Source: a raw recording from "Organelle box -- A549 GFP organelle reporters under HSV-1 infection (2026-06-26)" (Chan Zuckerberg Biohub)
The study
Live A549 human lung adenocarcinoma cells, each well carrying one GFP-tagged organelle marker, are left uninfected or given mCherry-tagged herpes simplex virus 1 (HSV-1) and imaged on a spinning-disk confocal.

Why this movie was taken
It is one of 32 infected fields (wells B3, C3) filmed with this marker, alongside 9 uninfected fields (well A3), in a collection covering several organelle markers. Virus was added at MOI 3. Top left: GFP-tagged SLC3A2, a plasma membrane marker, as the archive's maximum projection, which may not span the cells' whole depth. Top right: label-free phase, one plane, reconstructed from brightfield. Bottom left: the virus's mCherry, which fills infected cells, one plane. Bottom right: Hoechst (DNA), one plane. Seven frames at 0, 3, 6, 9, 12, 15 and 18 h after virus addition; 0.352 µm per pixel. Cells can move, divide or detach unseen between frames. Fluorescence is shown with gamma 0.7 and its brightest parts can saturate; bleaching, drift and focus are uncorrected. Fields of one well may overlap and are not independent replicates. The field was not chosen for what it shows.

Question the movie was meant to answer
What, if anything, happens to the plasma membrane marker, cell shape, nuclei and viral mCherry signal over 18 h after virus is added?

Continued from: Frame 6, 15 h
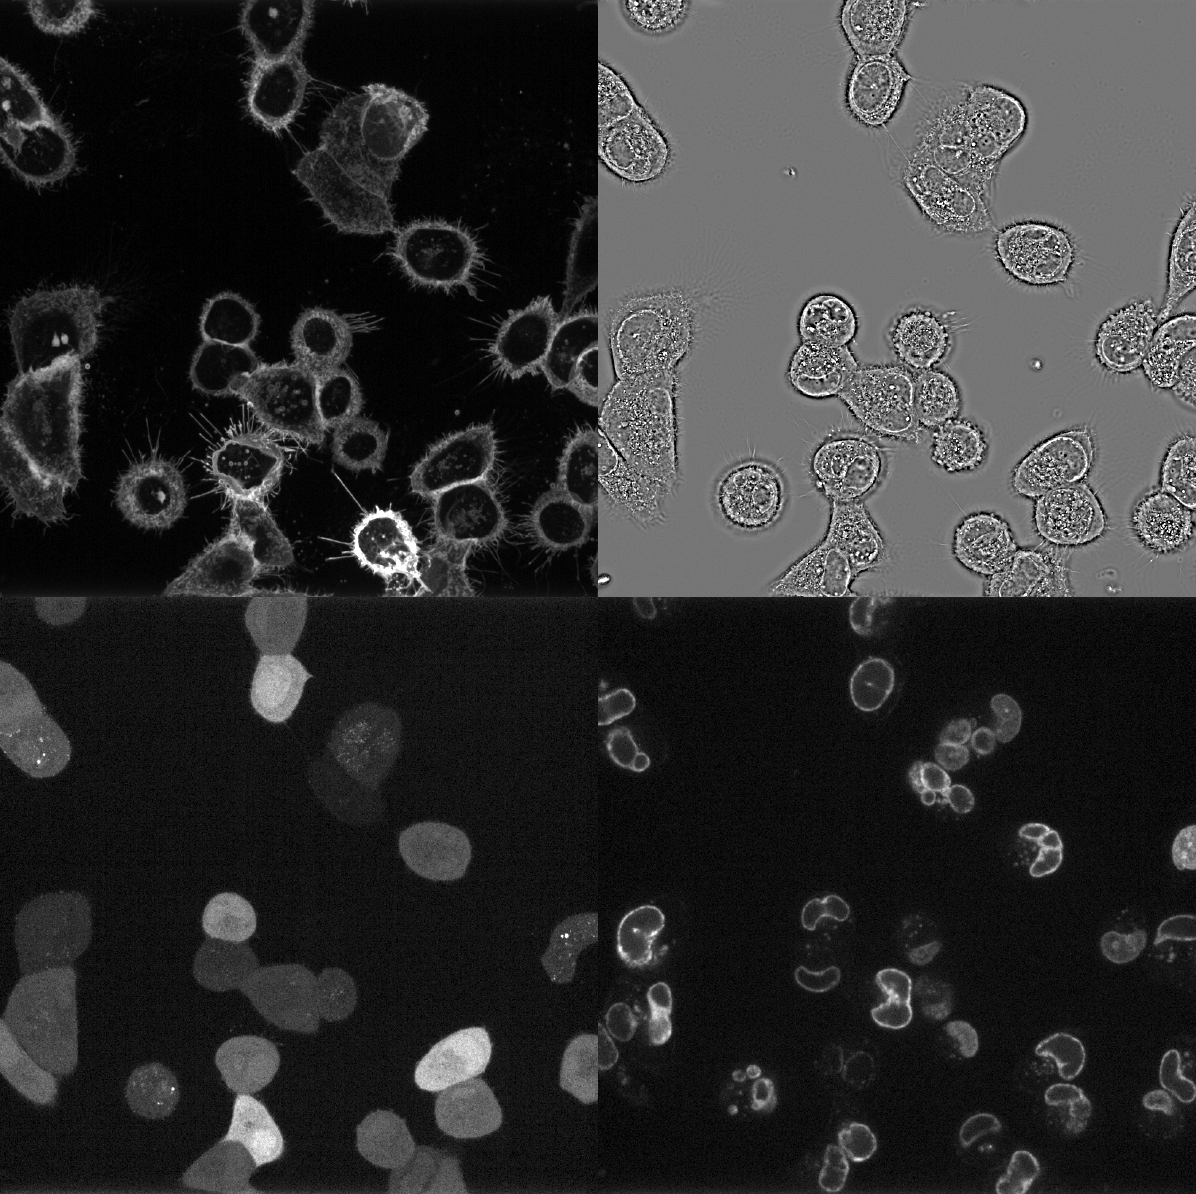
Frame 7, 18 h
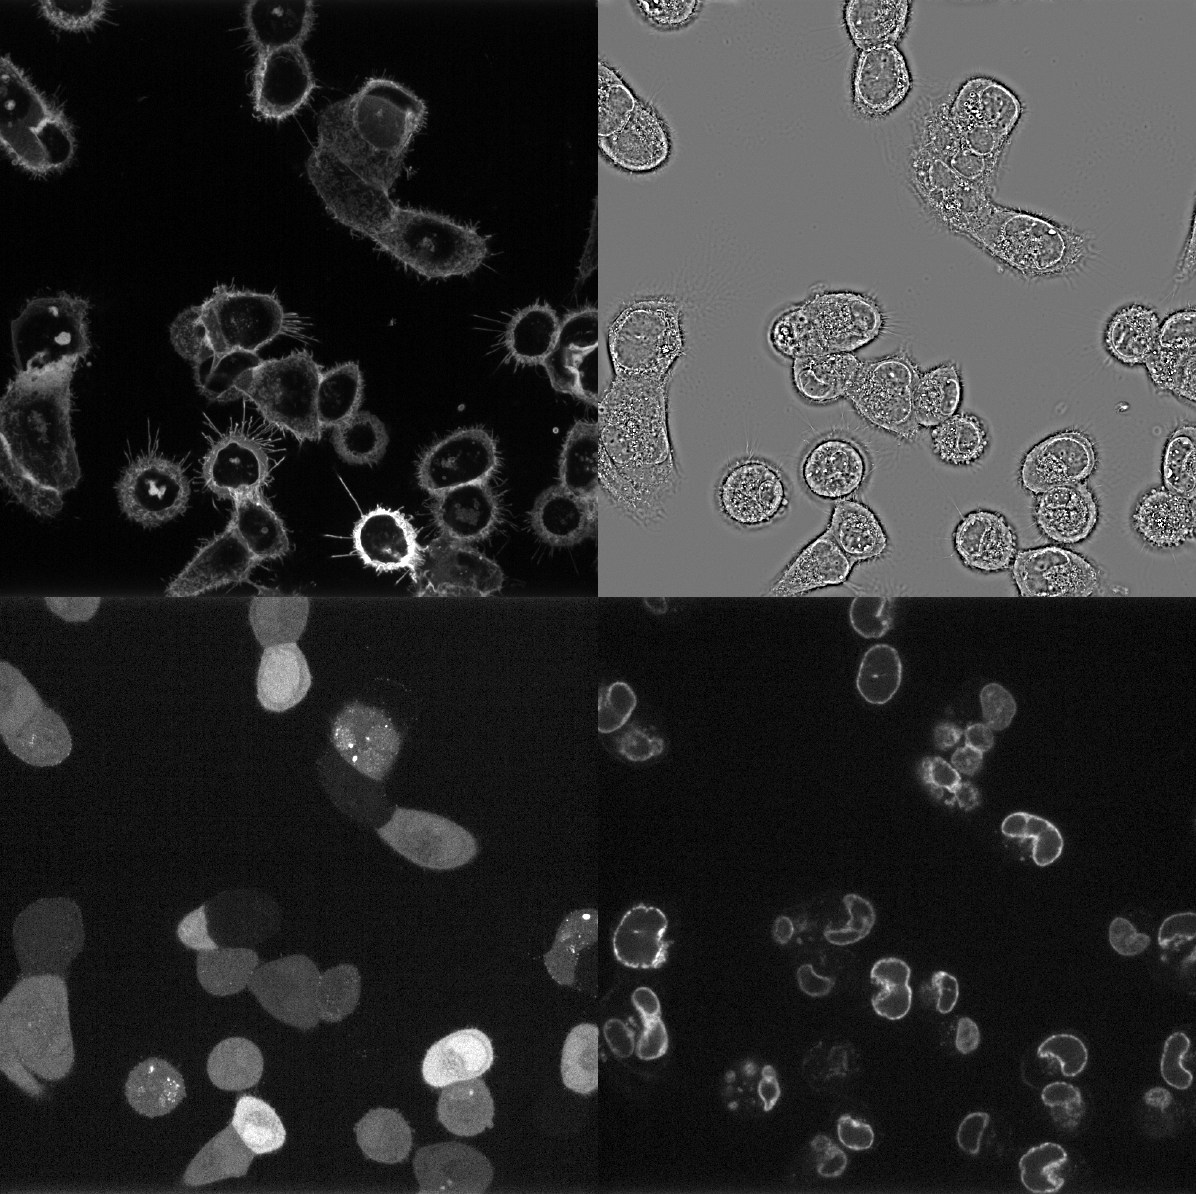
Most cells are now in late infection but still hold their mCherry and keep an SLC3A2-outlined surface, so widespread lysis has not begun. That surface is dimmer, however: SLC3A2 over the field is down to about 30% of its 0 h signal, with no matching loss in uninfected fields. Even the two multinucleated cells that stayed spread have faded strongly, so domed tops leaving the projection cannot explain it all. Reduced synthesis under viral host shutoff, uptake or shedding are possible causes.

Viral replication still appears to be enlarging nuclei: the upper cell of the left group has gone from a bean-shaped to a rounder Hoechst-poor nucleus, some 15% larger in section, with beaded chromatin at its rim. In several of the brightest cells mCherry is stronger in the nucleus than in the cytoplasm.

Movement continues. In the central group, a rounded cell near reporter background at 15 h has apparently shifted onto its positive neighbour, whose mCherry is now confined to a wedge. The mover has faint mCherry and a chromatin rim around a Hoechst-poor interior, so it too is probably infected; another small rounded cell stays near background. The sharp reporter boundary argues against fusion of this pair.

The upper multinucleated cell's puncta have become larger and brighter, probably aggregates or endosomes. Internal SLC3A2 has gathered into larger juxtanuclear bodies in some cells, consistent with disturbed trafficking. The oval cell beside the upper cluster has elongated against it while the first reporter-positive cell has rounded again, so shape remains dynamic.

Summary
HSV-1 turned these A549 cells' nuclei over to viral replication, while their cell bodies withdrew from the substrate but mostly stayed attached. At 0 h the cells were spread and lacked mCherry. Three had rounded by 3 h and many by 6 h, leaving SLC3A2-positive retraction fibres. Only one cell clearly expressed mCherry at 6 h, with a trace in the upper-chain pair; about seventeen did at 9 h, and most did by 12–18 h. Unequal levels probably reflect differences in genome dose, entry time or progress of infection.

Chromatin was pushed to the nuclear rim in a few cells at 6 h and in half or more of measured nuclei from 12 h, leaving Hoechst-poor interiors. HSV-1 replication compartments are known to do this [PMC6832731], and are the likeliest cause here. SLC3A2 still outlined cells at 18 h but dimly, and internal bodies became prominent from 12 h. Some cells re-spread, elongated or moved over neighbours. Surviving outlines and retained mCherry suggest that most membranes remained intact, without showing whether virus was released.

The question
The movie answers this largely, with the uninfected fields as comparison. Cells retract and round between 0 and 6 h, with partial re-spreading at 15–18 h: cover falls from 67% of the field to 42% at 6 h and 29% at 18 h, while three uninfected fields filled from 59–69% to 93–98%. mCherry is faint in one cell at 3 h, clear at 6 h, widespread from 9 h and brighter later; uninfected fields have none. Chromatin margination begins at 6 h and is strongest at 12–18 h, against 0–4% of uninfected nuclei. SLC3A2 signal over the field falls to about half by 6 h and 30% by 18 h, repeated in two other infected fields and absent from uninfected ones, so bleaching is unlikely. The projection may miss domed tops, but cells that stayed spread also dimmed. Viral host shutoff by vhs [PMC7925104] could cut SLC3A2 supply; nothing here reports it.

Viral expression and chromatin margination are well linked. Early rounding often precedes mCherry, and one strongly positive cell was still angular at 9 h, but field-wide rounding occurs only with virus. Infection is therefore the likely cause, unless the inoculum itself contributes.

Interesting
1. A prometaphase-like cell at 6 h gave way to two small cells at 9 h, then one with several small nuclei and punctate mCherry at 15–18 h. HSV-1 ICP0 is known to disrupt centromeres [PMC3447814], so infection may have caused faulty segregation. However, an uninfected cell also apparently went from condensed chromosomes to several nuclei, so spontaneous error is quite possible. Confidence in abnormal mitosis is moderate, in viral cause low. Test with frequent imaging and counts of mitotic errors in both conditions.

2. SLC3A2 seams show the upper cluster's small nuclei belong to two adjacent cells. The lower is faintly positive at 9 h and still dim at 18 h; the upper gains diffuse and punctate mCherry at 15 h. Both stay spread. Multinucleate cells may express slowly, or have received less virus. Confidence is low; count genomes and ICP4 by nuclear number.

3. Juxtanuclear SLC3A2 bodies enlarge by 18 h as the surface dims, suggesting endocytosis or blocked secretion. Similar bodies appear in another infected field and are not obvious in uninfected ones. Confidence is moderate that they are internal, low on mechanism. Test with surface-antibody uptake and TGN46, EEA1 and LAMP1 staining.

